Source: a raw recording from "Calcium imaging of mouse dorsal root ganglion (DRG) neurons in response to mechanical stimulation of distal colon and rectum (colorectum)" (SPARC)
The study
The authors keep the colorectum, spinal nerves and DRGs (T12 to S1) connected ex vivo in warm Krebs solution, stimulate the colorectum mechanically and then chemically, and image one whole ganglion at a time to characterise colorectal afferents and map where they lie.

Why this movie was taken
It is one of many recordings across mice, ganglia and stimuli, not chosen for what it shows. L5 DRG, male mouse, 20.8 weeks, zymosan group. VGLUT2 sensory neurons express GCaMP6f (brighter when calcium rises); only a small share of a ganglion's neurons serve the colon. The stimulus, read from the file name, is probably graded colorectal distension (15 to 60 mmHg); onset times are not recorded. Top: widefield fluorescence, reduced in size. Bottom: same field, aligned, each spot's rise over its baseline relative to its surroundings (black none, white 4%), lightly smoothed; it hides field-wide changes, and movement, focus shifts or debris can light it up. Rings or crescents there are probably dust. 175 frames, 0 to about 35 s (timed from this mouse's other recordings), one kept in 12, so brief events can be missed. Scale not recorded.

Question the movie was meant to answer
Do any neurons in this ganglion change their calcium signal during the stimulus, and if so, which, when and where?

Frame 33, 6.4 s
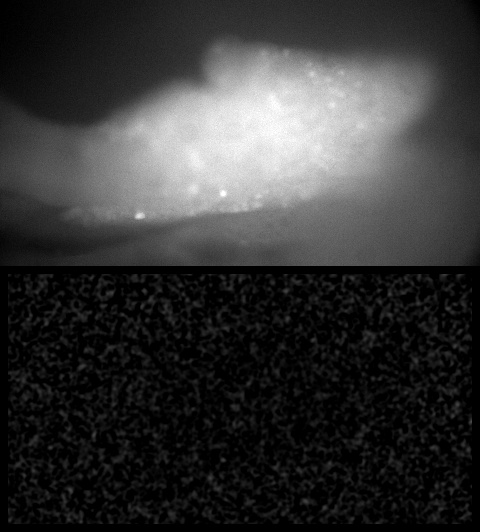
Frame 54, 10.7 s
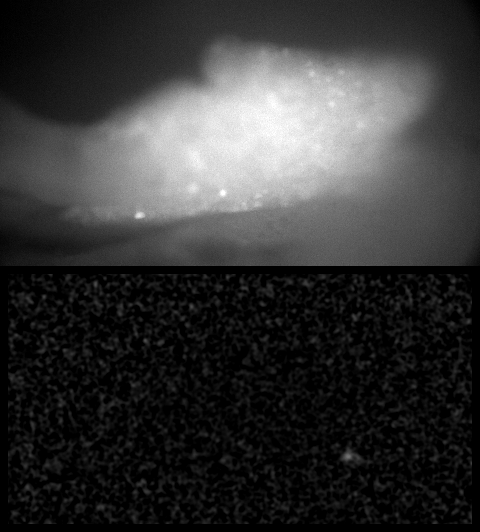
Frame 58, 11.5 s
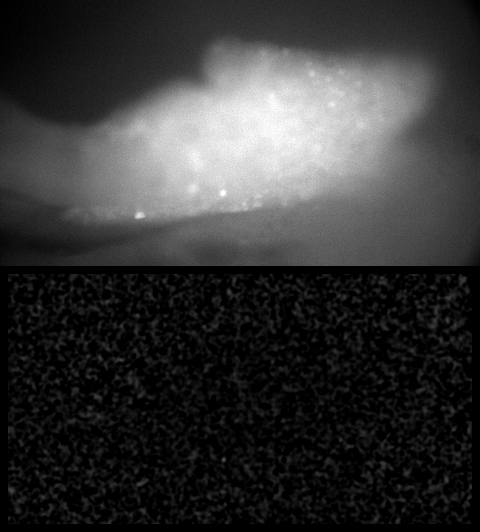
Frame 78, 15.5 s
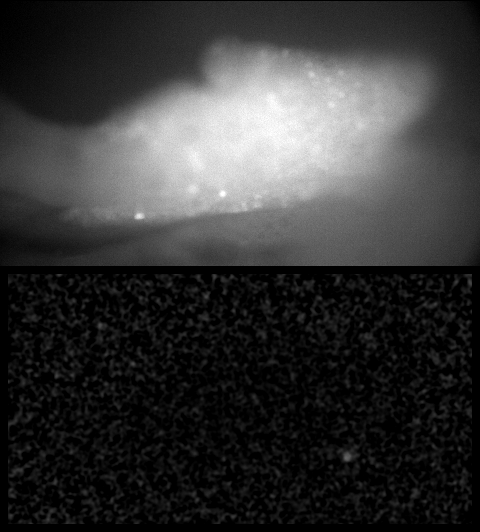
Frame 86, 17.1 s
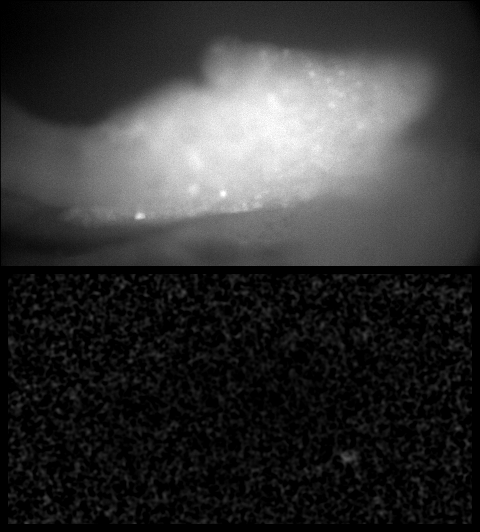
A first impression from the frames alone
Between early bursts the active site may sink below its own baseline, which suggests raised calcium later. In close-ups at about 6.4 to 8.9 s and 11.9 to 14.9 s, the flank site looks like a smooth dark hole about the size of the cell, darker than the surrounding noise. No comparable hole is obvious in the short gaps at 19.3 and 23.9 s. The map clips falls to black, so this is only suggestive. If real, the reference baseline lies above the cell's true rest, probably because residual calcium from frequent bursts raises it. The cell would then have a slow change in resting calcium beneath its bursts, and the burst sizes measured from that baseline would be underestimates. Neither the notes nor the summary considers this.

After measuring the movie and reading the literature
Dark hole marks a busy neuron's true rest
One sensory neuron is active for so much of this recording that the usual "baseline" is set above its resting level, so it looks darker than its surroundings in its two longest pauses; whether its resting calcium also rises slightly later cannot be told, because no later pause is long enough.

Two tests that the wider claim needs could not be run, and one came out against my first reading. There is no long pause late in the movie, and no drug silences the cell, so its late resting level is never seen. A decay constant that suits the early gaps (0.43-0.5 s) leaves the late minima 0.19-0.49% too high for a fixed floor.

What is seen is narrower and firm. In both of this neuron's two long pauses the rise map shows a smooth dark hole the size of the cell: radius 7.1 px against 2.8 px at controls, and gone in the later, shorter gaps. The raw images agree. Divided by its surroundings, the cell lies 1.3% below its own median, while all 130 controls of similar brightness stay within 0.33%. The hole is the burst's footprint inverted (r = -0.94).

The hole, as a hole, is made by the display's baseline; the low signal beneath it is real. The cell is more than 1% above its floor in 55% of frames, so a baseline near the 30th percentile lies about 0.5% above its rest. Rebuilding the map from raw frames with that baseline makes the early hole and no late one; a baseline from silent frames removes it; a rolling baseline puts it in the wrong place. The reader was right that burst sizes read from the map are too small, by about 0.5% before map scaling.

The hole is clear in 1 of 5 other movies, at 4 of 8 spots of a different ganglion in another mouse, one of them marginal. This same cell lacks a clear one in its three other recordings, in which it is less active. The T12 movie shows 0 of 6, but its spots are poor ones. Across 12 site-movie pairs, not independent, busier sites have larger holes (Spearman 0.86).

Why late minima stay 0.54% above the early floor (control spread 0.18%) is untested. Bursts 0.6-2.2 s apart, transients that last over a second and perhaps small firing in the gaps are the likeliest cause. A true slow rise of resting calcium remains possible (about 15%). That the late activity is distension is inference. Only one frame in 12 was kept, so firing within gaps may be missed.

The biology is known. The same laboratory reported that fluorescence needs 1-2 s to recover and that summation above 0.5 Hz lifts the baseline (PMC6513768; PMC7991386). Lidocaine revealed the lower true baseline of spontaneously active DRG neurons (PMC11017743), and pauses in tonic firing give negative deflections (PMC7815594). What is left is a practical note on one cell: a dark hole in such a map can flag a neuron seldom at rest.

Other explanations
(1) Genuine slow rise of resting calcium in the second half: about 15%. For: the unexplained +0.2-0.5% above; late minima 3 control sd high. Against: it is never seen directly (no late pause much over 2 s), unexplained part is only 1-3 control sd, larger bursts may have a slow tail, few minima. (2) Focus, bleaching or ring correction contributing to the late step: about 5%; shifts about 1 px. As cause of the hole under 2%: controls within 0.33%, same footprint as bursts. (3) Noise or clipping alone: under 1%; present in unclipped ratios. (4) Inhibition or undershoot below rest: under 2%; the trace flattens (slopes -0.16±0.12 and 0.00±0.10 %/s).

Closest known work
PMC6513768 (opened by passages) is nearest: same laboratory, preparation type and indicator; fluorescence returns to baseline in 1-2 s and above 0.5 Hz summation gradually raises it. Differs: driven electrically. PMC7991386 (opened by passages): same effect. PMC11017743 (opened by passages): lidocaine revealed the true baseline of spontaneously active DRG neurons, and the authors note the normalising baseline should already be raised; differs in GCaMP6s, in vivo, drug instead of natural pauses. PMC7815594 (opened by passages): tonic firing above 1 Hz reads as a high baseline and pauses as negative deflections; zebrafish and simulation. Left as new: only this instance in one cell's natural pauses.

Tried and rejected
My first version said a fixed floor predicts the late minima to within 0.1%. That used 0.6-0.7 s; the validation on early gaps gave -0.19 and -0.33% at those constants and +0.05 and -0.05% at 0.43 and 0.5 s, so the claim is withdrawn. Moving two burst peaks by hand improved the fit by about 0.06-0.1% at most; both versions are reported in a check. Lyr1_3s_S was counted as a marginal repeat and is no longer counted. The T12 layout was misread in checks and corrected in a check. Cannot be run: a long late pause, a drug that silences firing, the 11 of 12 frames left out, stimulus timing.

